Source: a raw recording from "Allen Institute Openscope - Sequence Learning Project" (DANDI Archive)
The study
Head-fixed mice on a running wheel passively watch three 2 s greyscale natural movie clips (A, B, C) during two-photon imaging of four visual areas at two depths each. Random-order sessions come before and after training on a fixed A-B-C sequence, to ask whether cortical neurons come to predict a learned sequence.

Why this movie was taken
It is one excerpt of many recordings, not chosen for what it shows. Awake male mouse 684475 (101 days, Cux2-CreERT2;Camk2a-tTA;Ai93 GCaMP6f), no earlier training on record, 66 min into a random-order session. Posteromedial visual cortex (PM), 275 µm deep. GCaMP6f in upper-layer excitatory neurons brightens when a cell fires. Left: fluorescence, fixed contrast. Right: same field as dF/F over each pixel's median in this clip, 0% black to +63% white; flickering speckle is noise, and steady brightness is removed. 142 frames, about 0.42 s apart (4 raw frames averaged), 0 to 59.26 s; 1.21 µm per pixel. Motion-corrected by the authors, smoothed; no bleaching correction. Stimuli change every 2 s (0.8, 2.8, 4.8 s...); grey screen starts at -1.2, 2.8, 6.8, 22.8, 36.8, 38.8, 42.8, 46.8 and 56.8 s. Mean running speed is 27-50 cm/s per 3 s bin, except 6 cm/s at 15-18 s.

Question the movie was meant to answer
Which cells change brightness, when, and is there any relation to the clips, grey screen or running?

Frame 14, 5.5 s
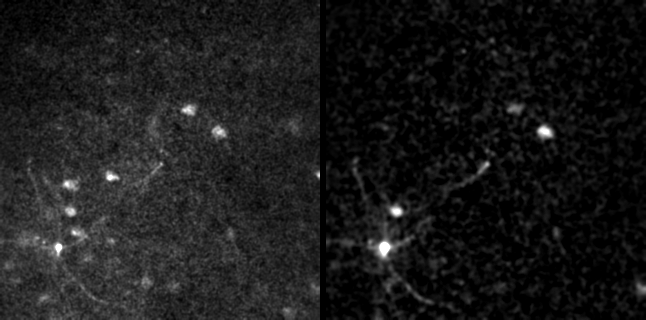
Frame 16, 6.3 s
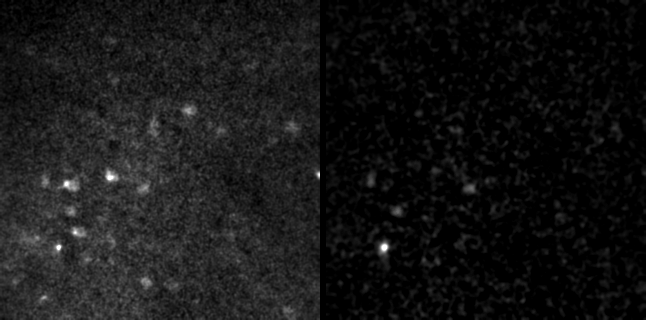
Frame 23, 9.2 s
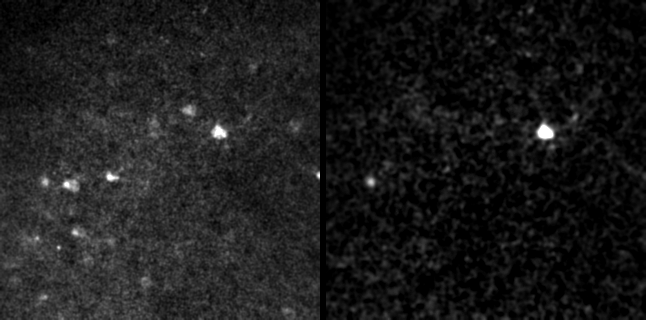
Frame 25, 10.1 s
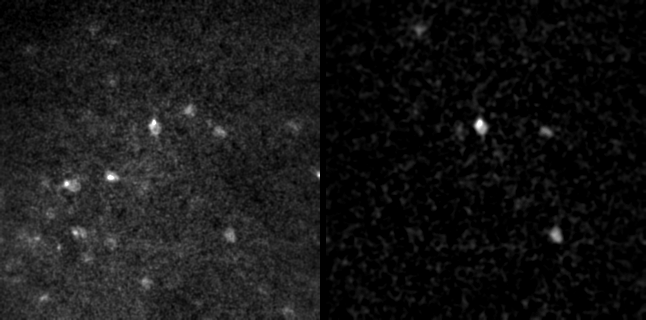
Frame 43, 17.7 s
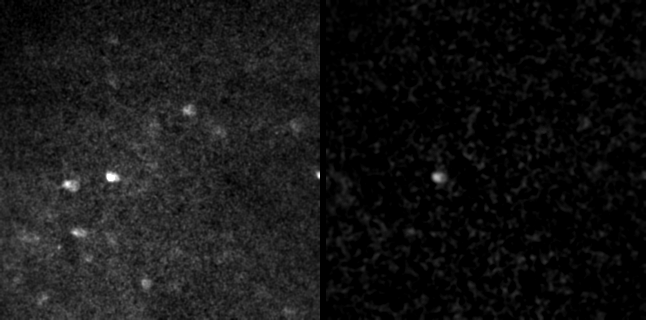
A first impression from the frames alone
Two neurons split the ten C showings: the edge soma fires early in exactly the three where the late-C cell is missing. Seen, combining notes and sheets: the edge soma is raised early in C at 5.5, 25.2 and 41.2 s. The late-C cell fires at 10.1, 12.2, 20.2, 28.2, 34.0, 50.0 and weakly 52.1 s, and misses only the C clips starting at 4.8, 24.8 and 40.8 s. If three edge events and three misses were placed at random among ten showings, exact coincidence would have a chance of 1 in 120, but I found the pairing afterwards. All three follow grey, although two other C clips after grey (8.8 and 48.8 s) took the late-C route. Inference: the same clip may drive alternative sequences depending on gaze, local competition or internal state, so the misses may not be random unreliability.

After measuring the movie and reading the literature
Two neurons alternate across clip repeats, possibly by chance
During one minute, one mouse neuron brightened strongly in just the three of ten showings of a clip where another stayed silent, but all three followed a grey screen, and once that is allowed for the match is no better than a 1-in-10 coincidence.

The decisive tests, both cells over the whole session with eye position and pupil, could not be run. Those that could do not support alternative routes through the clip.

Seen, in one pair in one movie: clip C appears ten times in this minute of posteromedial visual cortex. A central neuron fires about 1.2-1.4 s into seven showings, weakly in the last; a soma cut by the right border fires strongly in the first second of the other three. Edge peaks are 9.4, 12.1 and 13.7 noise units there and at most 2.7 elsewhere; late-cell peaks are 0.7-1.9 there and 4.7-12.1 in the other seven. This is robust to ROI size and surround subtraction. Averaging four raw frames, smoothing, the cropped border and dF/F scaling are unlikely causes: traces come from the fluorescence panel, residual motion is at most 0.35 px, and edge controls stay at or below 4.4 in the event windows. But 0.42 s sampling could hide small responses, and part of the edge soma is outside the field. The one-minute excerpt is what limits the sample to ten showings.

Against a clean split: the edge cell may be weakly raised at 8.8 s, when the late cell fires; its third event begins about 0.9 s before C, in grey; and the last late-cell response is under a cut-off of 5.

All three events follow grey. The reader's 1 in 120 treats ten showings as interchangeable; the edge cell is silent in the five that follow a clip, and the late cell never fails there. Within the five after grey, an exact match has a chance of 1 in 10. Shuffling within transition type gives p=0.08, against 0.007 freely; allowing for 21 pairs, 0.11 and 0.04; the exact within-grey test gives 0.09. The correlation there is strong, -0.91, but n is five.

If C took two routes, other cells should split alike. With this pair left out, the grouping ranks 6 of 10 within post-grey showings and 82 of 120 overall, while preceding grey against preceding clip ranks 4 of 252. Preceding stimulus is therefore the better-supported influence, though that comparison was also chosen afterwards and most cells are quiet.

My inference is coincidence between two unreliable, perhaps history-dependent cells. Gaze, state and competition are untested.

The pair could not be re-examined in any of five other movies: in the same mouse's training movie the edge soma is out of frame and the late cell's look-alike does not respond consistently.

No source paper was found. Nearest opened is PMC8397750: V1 movie responses as time-precise episodes with varying gain. What remains new is one unreplicated pair.

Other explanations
1. Gaze or internal state selects one of two patterns (about 12%). For: r -0.91 in five showings. Against: no such split in the other ROIs; onset cell fires in both groups. Most of those ROIs are quiet, so the population test is coarse. Eye and pupil were not available: untested.
2. Local competition (about 4%). For: the edge cell peaks earlier. Against: somata about 230 px apart; no strong opposition in other pairs (next r -0.45). The late cell shows no dip in edge events (-0.8 to 0.5), but it is near its floor, so a dip could be invisible.
3. Running (about 4%). Misses 40, 34, 50 cm/s; hits 36, 36, 40, 44, 31, 27, 33. Strong overlap; the single highest speed is a miss; three misses cannot test it.
4. Motion, focus or edge artefact (about 2%). Against: checks. One edge control with a small peak at 25.2 s (4.4) counts weakly for it.
5. A neighbouring process in the edge ROI (about 3%). Two puncta at (295,275) and (307,278) brighten at 39.9-40.8 s and at other grey times, but are dark at 41.2 s when the soma peaks. They could explain the pre-C rise, not the main events.

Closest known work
Nearest: PMC8397750 (opened, passages). Mouse V1, repeated natural movie; brief episodes precise in time, variable in gain across trials and weeks. Same: time-locked sparse responses that fail on some repeats. Differs: V1; no two-cell alternation or preceding-stimulus effect in the passages read. What is left as new is only one pair's 3/7 split in PM, which does not survive the transition control.
PMC11015011 (opened, passages): ensembles with co-active and inactivated cells in mouse visual cortex. Differs: gratings, hundreds of cells, not alternation between repeats of one clip.
PMC8967903 (opened, passages): running often goes with lower activity in PM yet higher reliability; no pairwise exclusion.
PMC10849505 (opened, passages): V1 sequence learning with gratings, grey-responsive cells, within-session drift; no alternation.
PMC4040453 (opened, passages): reliability and noise correlations in mouse V1.
PMC13738441 (not opened, abstract only): fixational eye movements explain most conditional rate variability in marmoset V1; makes gaze a plausible rival.

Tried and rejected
Needed tests that could not be run: whole-session traces of both cells, eye position, pupil (not in the files supplied). Run on checking: edge controls, exact within-grey permutation, population split; they left the pairing unsupported. Correction: my first draft said no edge control peaks at an event time; one does (y=200, 4.4 at 25.2 s). First punctum ROIs were about 10 px too low, corrected in a check. The fixed-threshold pair search misses this pair; the threshold-free test recovers it as the most negative of 21. No clear match to the onset cell in the training movie, so it was not used. The p values do not cover the reader's free choice of clip and time windows, so they are lenient.

